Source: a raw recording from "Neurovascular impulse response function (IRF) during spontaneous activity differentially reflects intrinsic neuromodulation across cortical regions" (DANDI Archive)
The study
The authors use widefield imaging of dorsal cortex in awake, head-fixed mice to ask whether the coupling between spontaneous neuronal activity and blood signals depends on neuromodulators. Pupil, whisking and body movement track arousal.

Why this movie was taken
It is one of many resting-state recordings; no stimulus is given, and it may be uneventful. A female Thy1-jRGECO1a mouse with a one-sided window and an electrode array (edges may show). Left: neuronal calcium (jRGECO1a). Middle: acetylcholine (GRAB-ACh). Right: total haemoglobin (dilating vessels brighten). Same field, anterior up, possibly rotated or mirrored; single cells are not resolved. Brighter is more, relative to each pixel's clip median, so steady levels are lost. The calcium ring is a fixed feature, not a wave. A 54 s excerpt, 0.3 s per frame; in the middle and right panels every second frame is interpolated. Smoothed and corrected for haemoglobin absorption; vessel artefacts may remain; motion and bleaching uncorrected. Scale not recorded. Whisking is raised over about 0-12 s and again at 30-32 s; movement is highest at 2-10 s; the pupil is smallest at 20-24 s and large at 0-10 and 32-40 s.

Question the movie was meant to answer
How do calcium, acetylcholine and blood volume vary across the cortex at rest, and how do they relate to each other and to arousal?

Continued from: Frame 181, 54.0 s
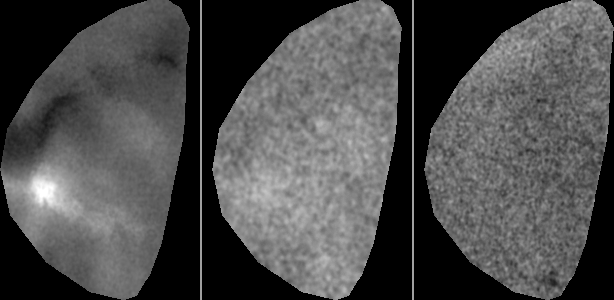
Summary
Excitatory neurons, cholinergic axons and blood vessels interact across dorsal cortex. Neuronal activity can dilate nearby arterioles, while arousal systems act on both neurons and vessels. During strong movement (about 2–10 s), calcium rose in repeated bouts, broadest at 7.8 s as acetylcholine peaked. Blood volume stepped up everywhere at 1.8 s, then medially followed the bouts by about a second, with a last peak at 10.8 s as calcium fell. Acetylcholine dropped sharply as movement stopped. Brief regional bouts then alternated between lateral, medial, frontal and posterior territories, probably through recurrent excitation cut short by inhibition. Near the smallest pupil, a strong lateral bout at 22.2 s preceded a cortex-wide blood-volume rise peaking at 24.0–24.6 s as the pupil widened. Blood volume was lowest at 33.6 s; acetylcholine and calcium were lowest at 34.8 s. A small body movement at 38–40 s came with an acetylcholine surge and the broadest later calcium bout (39.9 s). An intense posterolateral calcium focus ended the clip at 54.0 s.

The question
Partly answered. Calcium was the most regional and fastest signal, acetylcholine was broader, and blood volume had two parts. After the cortex-wide average was removed, local blood volume followed local calcium by about 1 s (correlation about 0.5 at 1.2 s, chance about 0.15), in nearly every region, and likewise in four other recordings. The other part rose or fell everywhere at once (1.8, 19.2, 22.2–24.6, 31.2–34.8 s), as in other work where a global blood component tracks pupil-linked arousal (PMC4922613). Calcium, acetylcholine and blood volume were all high during movement, but after 12 s acetylcholine had almost no relation to pupil size, including lows at 26.7 and 34.8 s with a large pupil. Local coupling was not clearly different at high and low acetylcholine. One short clip, with interpolated frames and possible residual absorption, cannot exclude such an effect.

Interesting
1. Some calcium territories recur in the same place: a medial–lateral pair (4.2, 6.3, 39.9 s), each time around body movement, and a posterior patch (36.3, 39.0 s). A frontal focus also recurs (29.7, 35.4, 44.7, 51.6, 52.8 s), but beside a vessel junction. They may be limb, visual and orofacial networks. Confidence is high for recurrence of the pair and patch, low for identity. Test by sensory mapping, atlas registration and clustering of long recordings.

2. Acetylcholine and global blood volume are out of step rather than simply opposite. After 12 s, blood volume tended to rise about 1.2 s before acetylcholine and to fall 0.6–1.2 s after it; at the same instant they were only weakly opposed. A shared arousal rhythm, with noradrenaline constricting arterioles, could do this, since noradrenergic and cholinergic axons both track arousal (PMC5105162, PMC10238096). Against a general rule, two other mice showed acetylcholine and blood volume rising together, whereas noradrenaline opposed blood volume in the one recording that imaged it. Confidence is low to moderate, because the clip is short and residual absorption may contribute. Test with a ligand-insensitive GRAB mutant, simultaneous noradrenaline imaging and adrenergic blockers.

3. The posterolateral focus at 54.0 s is intense while the anterolateral edge is low, with a weaker band toward posteromedial cortex and a local acetylcholine-sensor rise. It lies close to the peak of the 22.2 s bout. It could be a sensory area, perhaps whisker barrel cortex, engaging linked regions; the sensor rise may be crosstalk. Confidence is moderate that it is neuronal, low about its identity. Test by whisker mapping, checking whisker video and the following seconds, and silencing the focus to see whether the band disappears.

